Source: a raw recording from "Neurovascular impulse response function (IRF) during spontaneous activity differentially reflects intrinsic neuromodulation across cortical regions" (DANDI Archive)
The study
The authors image the dorsal cortex of awake, head-fixed mice during spontaneous activity and ask how neuronal activity, blood signals, release of norepinephrine or acetylcholine, and arousal relate.

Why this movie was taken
One of many resting recordings from several mice, not chosen for its content; it may be uneventful. Male Thy1-jRGECO1a mouse, GRAB-ACh sensor, no stimulus. Wide-field view of one hemisphere, front up, midline at right; single cells not resolved. Four simultaneous panels of the same field, left to right: neuronal calcium (-8.7 to +6.8% dF/F), acetylcholine (-17.2 to +23.9% dF/F), total hemoglobin (blood volume, -1.4 to +2.2 uM), deoxyhemoglobin (-4.2 to +4.9 uM); brighter means more. These are smoothed change-from-baseline movies, two frames averaged, about 0.2 s per frame, 0 to 37.4 s, an excerpt of a longer run. Motion and bleaching were not corrected for this clip. Ruler-straight lines are not tissue; vessel outlines or dimming in panels 1-2 can be artefacts. Black is outside the mask. Pupil 0.15-0.22 of eye diameter (run median 0.19); whisking 0.06-0.19 (run median 0.07, maximum 1). No spatial scale.

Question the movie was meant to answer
How do spontaneous calcium, acetylcholine and hemoglobin signals vary over time and across cortical regions, and how do they relate to each other and to arousal?

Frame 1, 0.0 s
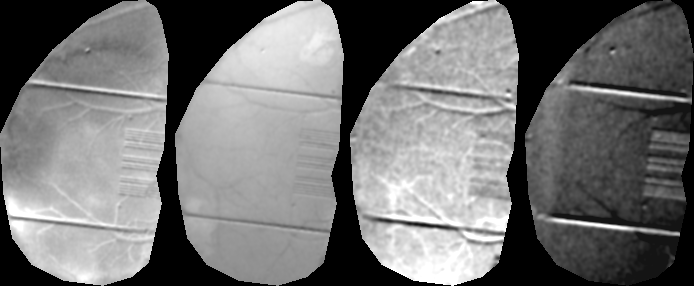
The dorsal cortex of an awake mouse is running without a stimulus, so any change arises from its own activity and arousal state. Thy1-expressing excitatory neurons carry jRGECO1a, which reports summed calcium from spiking and neuropil. GRAB-ACh reports acetylcholine, released mainly by basal forebrain axons. Normally, active neurons and neuromodulators relax arterioles within about a second. Inflow then exceeds oxygen use, so total hemoglobin rises while deoxyhemoglobin is washed out, notably from veins draining toward the midline. The recording asks how tightly these steps follow one another, and arousal, across regions.

The clip opens with the cortex already hyperemic. Total hemoglobin is above baseline over most of the hemisphere, most strongly in posterior cortex and along branching surface vessels, while deoxyhemoglobin is below baseline nearly everywhere and lowest in the large veins and near the posterior midline. Acetylcholine is also raised, most in frontal cortex. Calcium is regionally split: higher posteriorly, lower in frontal and lateral areas; its vessel-shaped pattern is probably residual blood absorption. Blood is therefore oversupplied where calcium is not uniformly high, which probably reflects an activity or arousal episode just before the clip, though one frame cannot show that.

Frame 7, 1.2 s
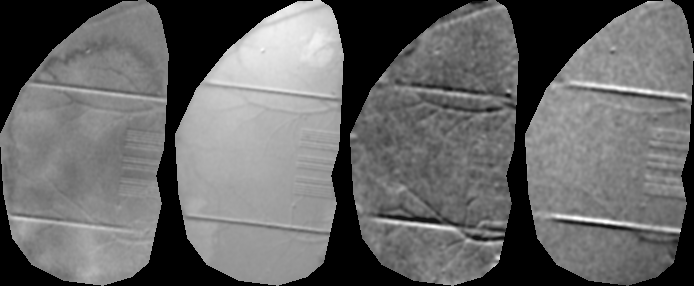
The cortex's oversupply of blood is ending: in about a second, total hemoglobin falls across the hemisphere, most steeply from about 0.4 to 0.8 s, to near or slightly below baseline, while deoxyhemoglobin climbs back to about baseline, last in posterior-medial cortex. Less inflow would explain both, since blood volume drops and deoxyhemoglobin is no longer washed out, probably because arterioles are regaining tone. The speed is unusual for vessels, though. Paired bright and dark edges on the large vessels reverse, a sign of small displacement, but the finer branching tree fades steadily along with the blood volume, which fits vessels emptying.

Excitatory neurons also quieten posteriorly, where jRGECO1a falls from its high; a small patch in central cortex brightens and fades by 1.2 s. Calcium ends more uniform, slightly below baseline.

Acetylcholine instead surges briefly: GRAB-ACh rises from about 10 to 13% above baseline by 0.6 s and is back at its starting level by 1.2 s, still highest frontally. Cholinergic axons may release a short burst as arousal shifts. Less hemoglobin absorption could add to the rise, but not to the decline that follows while blood volume stays low.

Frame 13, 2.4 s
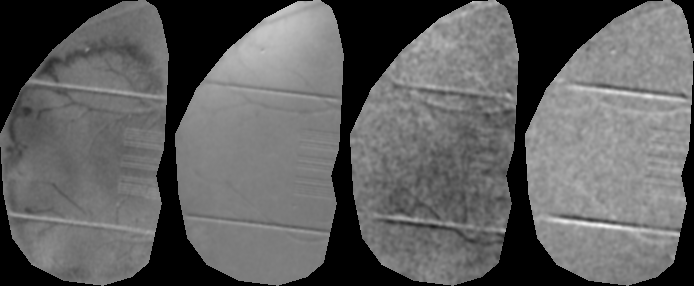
The acetylcholine surge is now subsiding. GRAB-ACh dims steadily over the hemisphere, to near baseline in central and posterior cortex; frontal cortex falls furthest but stays highest. Basal forebrain axons are probably releasing less while acetylcholinesterase clears the transmitter, the sensor's unbinding smoothing the decline. Blood absorption may contribute, but GRAB-ACh also falls in central cortex, where total hemoglobin stays low.

Excitatory neurons remain mostly below baseline. A patch in mid-frontal cortex flares at 1.6 s and fades by 1.8 s, a brief local burst. Blood volume there rises about 0.4 uM relative to the hemisphere by 2.4 s, so a local response is possible, although it is part of a broader frontal recovery. The sharpening dark vessels in the calcium image are probably hemoglobin absorption.

Total hemoglobin partly recovers frontally and laterally, while central-medial cortex stays below baseline, so the blood signal is now regionally split. Deoxyhemoglobin drifts modestly above baseline, consistent with oxygen use slightly outpacing reduced inflow.

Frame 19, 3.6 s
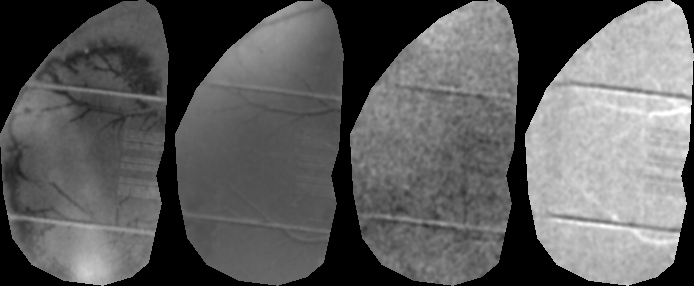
The cortex is now drawing down its oxygen. Deoxyhemoglobin rises steadily over the whole hemisphere from 2.6 s, to about 2.5 uM above baseline, and is highest in large veins near the midline. Total hemoglobin sinks further in central-medial cortex, lowest at 3.2 s, then eases back toward baseline. More deoxyhemoglobin without more blood means a less oxygenated pool, probably because slower inflow leaves more time for extraction. This strengthens the earlier undersupply reading.

Excitatory neurons meanwhile become active in patches. jRGECO1a brightens in central-lateral cortex by 3.0 to 3.2 s, then shifts into a narrower band, while a posterior focus, possibly visual cortex, appears at 3.2 s and intensifies through 3.6 s. No local blood-volume increase accompanies it yet, as expected for a delayed vascular response. Averaged over the hemisphere, though, calcium falls from about -3 to -4%; darkening vessels there may partly reflect rising deoxyhemoglobin absorption.

GRAB-ACh keeps falling, below baseline in central and posterior cortex and now medially in frontal cortex. Local bursts therefore emerge while acetylcholine and overall calcium decline. The pupil narrows over the same seconds, from 0.21 to 0.16 of eye diameter, which supports falling arousal.

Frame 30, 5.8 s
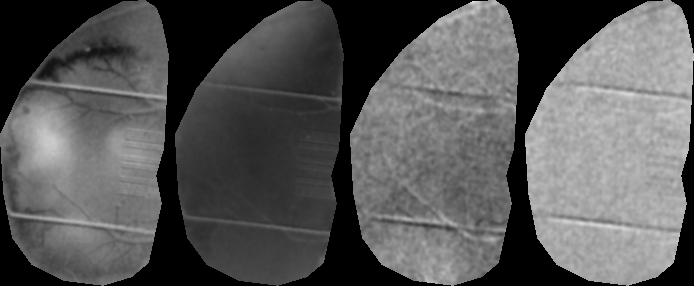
The cortex is being resupplied with blood after its oxygen drawdown. Total hemoglobin rises from about 4.0 s to a maximum at 4.8 to 5.2 s, strongest posteriorly and frontally, while deoxyhemoglobin peaks at 4.4 s and then drops across the hemisphere by 5.4 s. These opposite changes suggest inflow outpacing extraction. The posterior rise follows the posterior calcium focus by about a second, reaching about 0.6 uM above the hemisphere average, as expected for neurovascular coupling. The frontal rise has no matching burst, so a shared vascular or arousal drive probably contributes. The overshoot is brief: by 5.8 s blood volume has eased and deoxyhemoglobin has partly rebounded.

Excitatory neurons shift their activity forward. jRGECO1a flares again posteriorly at 4.6 s and then fades, as a lateral focus builds from about the same time; by 5.8 s a strong burst fills anterior-lateral, probably somatosensory, cortex, with a weaker medial patch. Separate foci suggest linked areas rather than one spreading wave.

GRAB-ACh, after brief fluctuations, falls steeply from 5.0 s to its lowest yet while total hemoglobin is not rising, so acetylcholine is probably truly falling. This supports the low-arousal, synchronous reading.

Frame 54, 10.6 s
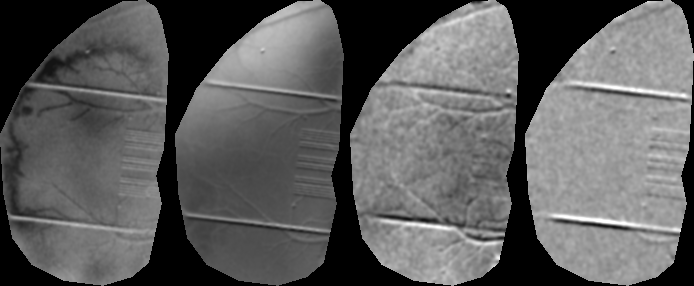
Acetylcholine release is probably recovering, first in one region and then widely. GRAB-ACh brightens in frontal cortex, chiefly laterally, by 6.6 s while the medial frontal edge stays low. It then falls nearly everywhere from about 8.5 s, and central cortex reaches about -17% at 9.6 s. By 10.6 s it has rebounded across the hemisphere by roughly 6 to 10%, leaving central cortex still about 7% below baseline. The early frontal rise suggests separately recruited cholinergic axons, the later rebound a shared drive.

Excitatory neurons keep firing in brief patches. The anterior-lateral burst is over by 6.0 s, and posterior cortex is active from 6.2 to 6.8 s. Smaller lateral foci follow, then broader lateral activity at 9.6 to 9.8 s, set between hemisphere-wide calcium drops at 9.4 s and about 10.4 s. jRGECO1a is still low nearly everywhere at 10.6 s as acetylcholine rises, perhaps because arousal is breaking up synchronous activity, or because the neurons have entered a shared silent period.

Deoxyhemoglobin falls from a high at 6.2 to 6.4 s, climbs again to 9.6 s, then eases but stays above baseline. Blood volume remains greater posteriorly and frontally than in central-medial cortex. The large anterior-lateral burst is followed by only a slight local increase, so coupling looks weak for this event.

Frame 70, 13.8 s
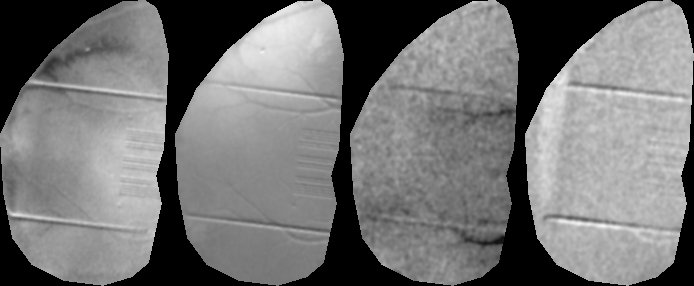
Excitatory neurons switch from brief, scattered bursts to a widespread activation. jRGECO1a rises in lateral cortex from 11.6 s, peaks at 12.2 s in one compact patch, perhaps barrel cortex, while posterior-lateral cortex dips, then appears farther back by 12.8 s and in frontal cortex at 13.0 to 13.2 s. By 13.8 s calcium has jumped over most of the hemisphere within about 0.2 s, strongest in medial central-posterior cortex. Lower blood absorption alone is unlikely to explain this, since deoxyhemoglobin is still high at that moment.

GRAB-ACh climbs to 11.6 s, sags centrally by 12.8 to 13.2 s while staying high frontally, then rises again, just before and then with the calcium, now including medial frontal cortex. The pupil widens over these seconds, from 0.15 to 0.18 of eye diameter, so the shared rise probably marks an arousal shift. It weakens my earlier view that rising acetylcholine accompanies calcium suppression.

Blood supply has swung beforehand: deoxyhemoglobin dips almost to baseline at 12.0 to 12.2 s and rebounds to about 2 uM, while total hemoglobin falls to its low at 12.8 s and partly recovers by 13.8 s. Any vascular response to the widespread activation would lag this frame. The straight-edged lateral deoxyhemoglobin band is an artefact.

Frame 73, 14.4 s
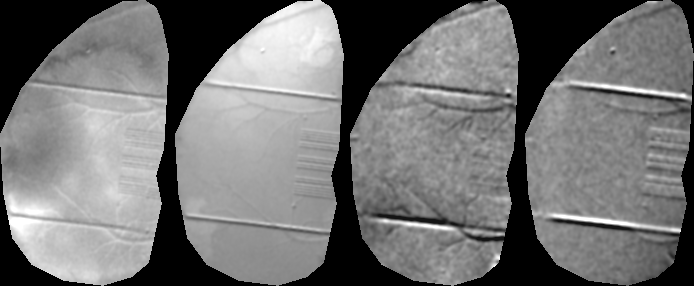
The widespread activation peaks medially and splits by region, while acetylcholine keeps building. Excitatory neurons in medial central cortex drive jRGECO1a to about 5% above baseline at 14.0 s, with a second high spot in posterior cortex. By 14.2 s lateral-central cortex has dropped below baseline while posterior-lateral cortex stays high, and by 14.4 s the medial signal has eased while posterior cortex is brightening again. Lateral inhibition or withdrawal of input could explain this split, but that is a guess.

Cholinergic axons appear to be releasing more broadly: GRAB-ACh rises steadily, highest frontally but now clearly above baseline centrally and posteriorly too. Its rise outlasts the medial calcium peak, as expected for sustained arousal and a slower sensor.

Deoxyhemoglobin falls toward baseline, and total hemoglobin edges up by 14.4 s, perhaps the start of resupply. The first deoxyhemoglobin drop, more than 1 uM within 0.2 s and nearly equal in every region, is too quick and too uniform to be a local response to the calcium peak. Edge contrasts on the largest vessels swing back and forth every couple of seconds in a steady rhythm, so a small regular displacement, perhaps respiratory or cardiac, makes edge detail there unreliable.

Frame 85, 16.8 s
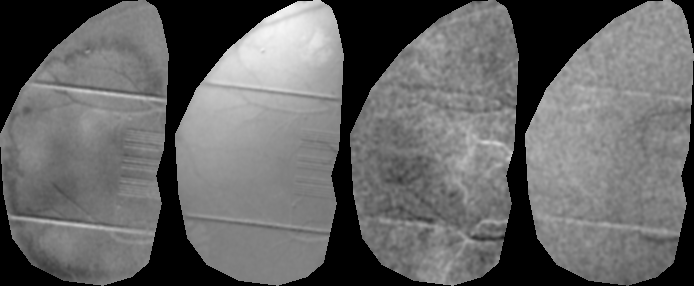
The cortex now answers the widespread activation with a clear wave of functional hyperemia. Excitatory neurons surge a second time: jRGECO1a reaches about 6% above baseline in medial and posterior cortex at 15.0 s, its highest so far, while lateral-central cortex stays low. Total hemoglobin climbs from 14.6 s to a maximum at 15.2 to 15.6 s, strongest in the same medial-central and posterior cortex, about 1.2 to 1.6 s after the first medial peak but only 0.2 to 0.6 s after the second. A branching tree of surface vessels fills, probably dilating arterioles, while deoxyhemoglobin drops well below baseline, most in veins near the midline: inflow exceeds oxygen use.

The response ends quickly. Blood volume falls laterally first, lingers in the medial vessels at 16.0 to 16.4 s, and dips below baseline laterally by 16.8 s as deoxyhemoglobin returns to about baseline.

Excitatory neurons stay active medially and posteriorly to 15.6 s, a weaker patch crosses anterior-central cortex at 16.0 to 16.2 s, and calcium is below baseline nearly everywhere by 16.8 s. GRAB-ACh peaks frontally around 15.2 to 15.6 s, as the pupil widens to 0.20, and then eases. Less blood absorption should brighten both sensors, so these declines are probably real, consistent with fading arousal.

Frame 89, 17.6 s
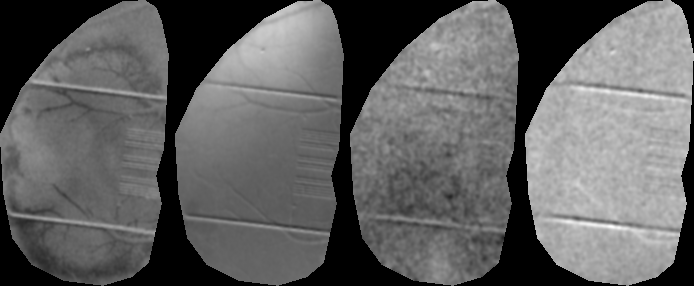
The cortex swings from oversupply back into oxygen drawdown, ending the hyperemic response. Deoxyhemoglobin climbs across the hemisphere to well above baseline by 17.6 s. The low-deoxyhemoglobin veins near the midline lose their contrast by about 17.2 s, as expected if washout outlasts the surrounding response there. Medial surface vessels lose their excess blood, and total hemoglobin sinks slightly below baseline in central-posterior cortex while frontal cortex stays above it. Arterioles have probably regained tone, so slower inflow allows more extraction. A surge in neuronal oxygen use is less likely, because jRGECO1a stays low.

GRAB-ACh falls everywhere, reaching about baseline or lower centrally and posteriorly while frontal cortex stays highest. With total hemoglobin falling centrally, acetylcholine is probably being cleared as arousal fades.

Excitatory neurons recover slightly in lateral cortex by 17.6 s, while posterior cortex falls furthest, to about 4 to 5% below baseline. Darkening vessels in the calcium image probably reflect deoxyhemoglobin absorption, but the posterior fall is regional while deoxyhemoglobin rises nearly evenly, so neurons there have probably quietened.

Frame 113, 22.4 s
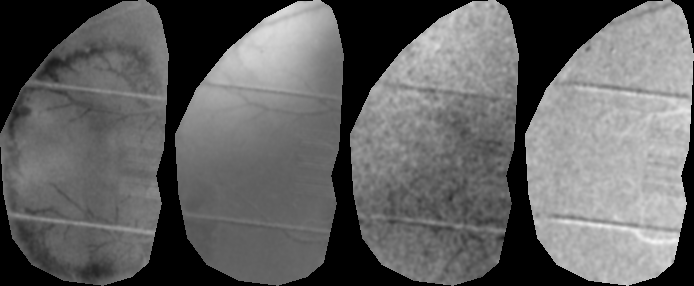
The cortex runs another activation-and-resupply cycle, this time with only a small acetylcholine rise. Excitatory neurons fire in a lateral focus at 18.4 s while posterior cortex falls silent, to about -8% laterally at 18.6 s, then burst in a medial-central band and posterior cortex at 19.0 s. By 20.0 s jRGECO1a has faded while total hemoglobin is high over most of the hemisphere and deoxyhemoglobin has dropped below baseline. Arterioles have probably dilated, with the peak about 1 s after the burst; the gain is largest in medial-central cortex. Washout outlasts the extra blood volume: at 20.8 s deoxyhemoglobin is still low, notably in a vein near the midline. By 21.6 s deoxyhemoglobin is high again and medial-posterior blood volume low.

GRAB-ACh rises about 4% with the burst, to 19.4 s, and reaches a central low by 21.2 s. Blood volume peaks as it is already waning, so large acetylcholine release is not needed for hyperemia here. It then jumps across the hemisphere by 21.6 s.

That jump accompanies a strong calcium burst in anterior-lateral cortex at 21.0 s, moving to lateral and medial frontal cortex by 21.6 s and gone by 22.0 s. Frontal-lateral blood volume then climbs from about 0.2 to nearly 1.0 uM by 22.4 s, against little change posteriorly, so coupling to this local burst is evident, although deoxyhemoglobin barely falls.

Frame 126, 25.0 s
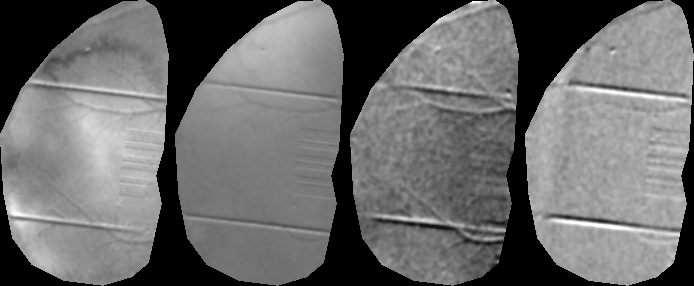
The cortex passes from patchy neuronal suppression into a second widespread activation, with acetylcholine rebounding alongside it. Excitatory neurons quieten first in posterior cortex at 22.8 to 23.0 s, then in anterior-lateral cortex at 23.2 s. Neither hemoglobin signal shows a matching patch, so these are probably brief local silent periods rather than absorption. By 24.6 s jRGECO1a is rising broadly, and at 25.0 s it is strongest in a medial-central band and at a posterior-lateral focus, while lateral-central cortex lags.

GRAB-ACh falls to a central and medial-frontal low at about 23.8 to 24.0 s, then rebounds, lifting central cortex from about -9% to just above baseline by 25.0 s. Its pattern becomes more even because central cortex gains faster than frontal-lateral cortex, which is also rising. As at 13.8 s, the shared rise suggests an arousal shift.

Blood supply has not yet responded: medial-central total hemoglobin remains below baseline, and deoxyhemoglobin has eased only partly. Hyperemia would be expected about a second later.

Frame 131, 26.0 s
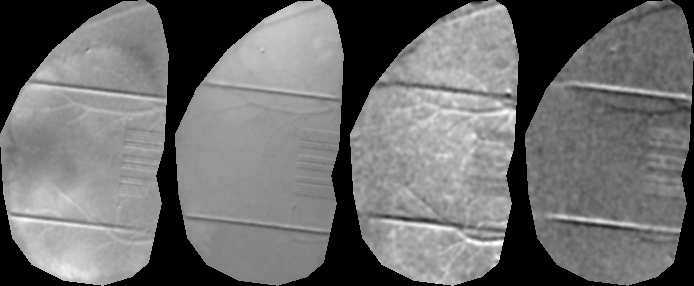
The cortex now delivers the hyperemia expected after the second widespread activation. Total hemoglobin starts rising everywhere by 25.2 s and gains most in medial-central cortex, about 1.2 uM by 25.8 s against 0.4 uM in frontal-lateral cortex, which began higher. By 26.0 s blood volume is above baseline over the hemisphere, with branching surface vessels probably dilating and filling. Deoxyhemoglobin falls below baseline by about 25.6 s, so inflow exceeds oxygen use. Blood volume peaks about 0.6 s after the medial calcium peak and gains most where calcium was strongest, which supports neurovascular coupling. The simultaneous smaller rise in frontal cortex, where calcium was weaker, also points to a shared arousal or vascular drive.

Excitatory neurons peak medially at 25.2 s and quieten by 25.8 s, while posterior cortex stays active and lateral-central cortex remains lower.

GRAB-ACh brightens to about 25.6 s across the hemisphere, then levels off. Rising blood absorption should dim it, so acetylcholine release is probably truly increasing, outlasting the calcium peak as at 14.4 s.

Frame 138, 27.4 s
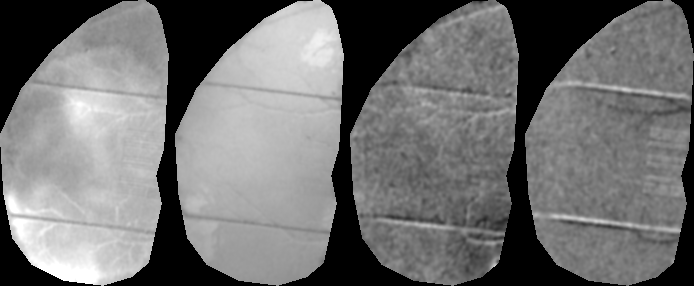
The hyperemic response ends while neuronal and cholinergic activity strengthen, so blood supply parts company with both. Total hemoglobin recedes from 26.2 s to near baseline by 27.4 s, and below it in posterior-medial cortex. Deoxyhemoglobin is lowest around 26.6 s, stays low to 27.2 s, then returns to about baseline, lingering low in veins near the midline. Arterioles are probably regaining tone.

Excitatory neurons intensify their posterior activity, especially posterior-laterally, and a second focus in anterior-central cortex, faint at 26.4 s, becomes strong by 27.4 s. Lateral-central and frontal cortex stay quieter. Posterior blood volume falls despite sustained jRGECO1a there, so local activity alone does not set blood supply.

GRAB-ACh climbs across the hemisphere, and a sharply bounded medial-frontal patch stands out increasingly. Lower blood absorption may add to the general rise, but the patch has no hemoglobin counterpart. The same patch was present at the start of the clip and again around 14 to 17 s, and it falls below its surroundings when acetylcholine is low. A fixed site that exaggerates the hemisphere-wide change, through denser cholinergic input, sensor expression or optical clarity, is therefore more likely than a separate local release event.

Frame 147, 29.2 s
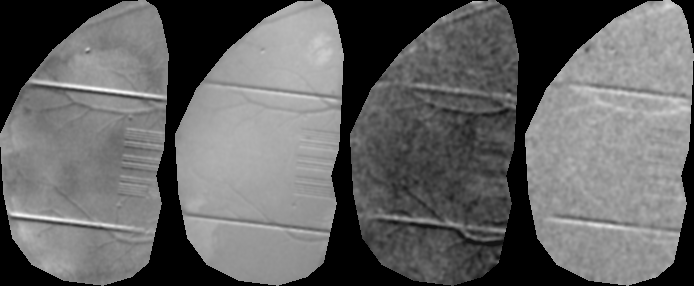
The cortex falls out of its activated state and back into oxygen drawdown. Excitatory neurons quieten in sequence: the anterior-central focus fades after 28.0 s, while posterior cortex stays strongly active until then and drops abruptly by 28.2 to 28.6 s. By 29.2 s jRGECO1a is near or below baseline over most of the hemisphere, apart from modest activity in an anterior patch. Changing absorption probably turns vessels darker in the calcium image, but deoxyhemoglobin rises too little by 28.4 s to explain the posterior drop.

Acetylcholine outlasts this decline. GRAB-ACh peaks at 28.2 s, then eases but stays above baseline; the medial-frontal patch shrinks to a remnant. Release is probably waning as arousal fades, although deoxyhemoglobin absorption may contribute.

Total hemoglobin sinks below baseline, most in central-medial cortex, while deoxyhemoglobin climbs about 1 uM above it, so inflow has probably slowed. No clear local hyperemia follows the anterior-central burst. Posterior-lateral cortex, which fired longest, keeps slightly more blood than its surroundings until 28.6 s, a small local response riding on a general decline. Coupling is therefore visible in one place and not in the other.

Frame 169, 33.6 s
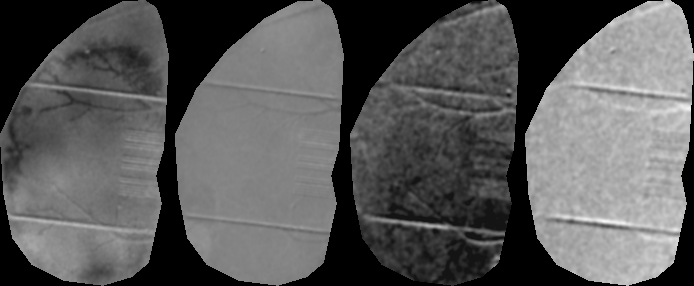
The cortex's blood supply swings between resupply and drawdown as acetylcholine wanes. By 30.0 s total hemoglobin has rebounded, most frontally and laterally, and deoxyhemoglobin falls to about baseline by 30.4 s. Total hemoglobin is low again by 31.0 s and deoxyhemoglobin high by 31.6 s, and a weaker recovery follows around 32.0 to 32.4 s. By 33.6 s posterior-medial blood volume is very low and deoxyhemoglobin strongly raised, suggesting reduced inflow and greater extraction. The first rebound follows a quiet neuronal period, so vasomotion or systemic drive probably contributes.

Excitatory neurons fire in successive regional bursts. After lateral and medial-central patches at 30.0 s, a frontal-lateral burst builds from 30.4 s to about 4% at 30.8 s, then activity passes to posterior-lateral cortex at 31.2 s. A broad rise at 32.4 s gives way to frontal activity at 32.8 to 33.2 s with posterior cortex suppressed. By 33.6 s jRGECO1a has dropped sharply frontally and laterally while posterior-lateral cortex is spared. The feathery dark branches in the calcium image follow vessels, so absorption probably shapes them, but neither hemoglobin signal shows a matching frontal arc, so the larger frontal swings are probably partly neuronal.

GRAB-ACh declines to a more even level and the medial-frontal patch disappears, consistent with falling release, yet it does not follow the blood swings.

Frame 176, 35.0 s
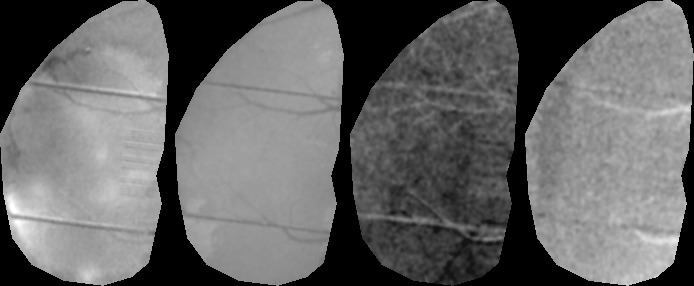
Excitatory neurons enter a third widespread activation, again with rising acetylcholine, while blood supply has yet to follow. After a brief lateral-central patch at 34.0 s, jRGECO1a plunges over the whole hemisphere at 34.2 s, to about -6%, the deepest trough of the clip. It then rises abruptly by 34.6 s in medial cortex and at a strong posterior-lateral focus; lateral-central cortex lags, partly catching up by 35.0 s. The darkest anterior-lateral branches follow vessels and probably reflect absorption, but the trough also takes in posterior cortex and is already lifting at 34.4 s while deoxyhemoglobin is still high. Much of it is therefore probably a shared neuronal silence just before the activation.

GRAB-ACh dips at 34.4 s, then climbs across the hemisphere to clearly above baseline. This repeats the pattern at 13.8 and 25.0 s, supporting an arousal shift. Total hemoglobin changes too little to explain both rises easily.

Blood volume partly recovers at 34.0 to 34.2 s, before the broad calcium rise, so that activation cannot have caused it. By 35.0 s posterior-medial blood volume is very low again. Deoxyhemoglobin falls but stays above baseline, especially in veins near the midline. Any hyperemic response would come later.

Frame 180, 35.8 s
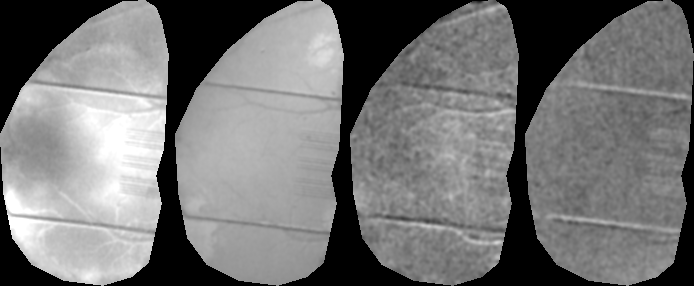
The cortex now receives the expected blood supply while its third widespread activation is still building. Excitatory neurons drive jRGECO1a sharply upward through medial-central cortex from 35.2 s, to nearly 6% at 35.8 s, and keep posterior-lateral cortex strongly active, while lateral-central cortex stays in a distinct low patch. Deoxyhemoglobin falls across both regions, so changing absorption cannot easily explain this split; suppressed or withdrawn input laterally is plausible.

Total hemoglobin rises from 35.2 s to slightly above baseline, most in medial-central cortex by 35.8 s, and deoxyhemoglobin drops below baseline by 35.6 s. Arterioles are probably dilating, about 0.6 s after the calcium onset at 34.6 s. Blood volume also recovers where calcium is low, so a shared arousal or vascular drive probably contributes.

GRAB-ACh brightens further, and the bounded medial-frontal patch returns from 35.2 s. Its recurrence in the same place suggests a fixed site of denser cholinergic input or sensor expression, revealed when release is high.

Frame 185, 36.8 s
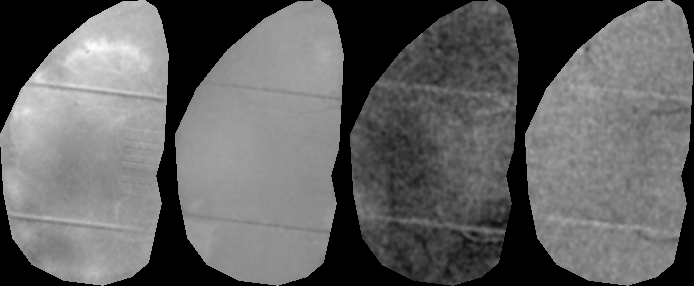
The third widespread activation breaks up, and its hyperemia proves brief and regional. Excitatory neurons in medial-central cortex quieten by 36.2 s, and the posterior-lateral focus fades more gradually. Total hemoglobin remains raised medially from about 36.0 to 36.6 s, after the local calcium peak, which supports coupling there. Laterally it is already falling by 36.2 s. By 36.8 s blood volume is well below baseline laterally, frontally and posteriorly, and deoxyhemoglobin has returned to about baseline from its low, consistent with renewed arteriolar tone.

Activity shifts forward: jRGECO1a builds in a frontal arc from 36.4 s and brightens anterior-laterally by 36.8 s. The arc brightens as deoxyhemoglobin rises, which argues against deoxyhemoglobin absorption as its cause, although falling blood volume may contribute.

GRAB-ACh dims across the hemisphere and the medial-frontal patch nearly disappears. Falling blood volume should brighten the sensor, so acetylcholine is probably being cleared as arousal wanes. This time its decline begins soon after the calcium peak, rather than outlasting it for long.

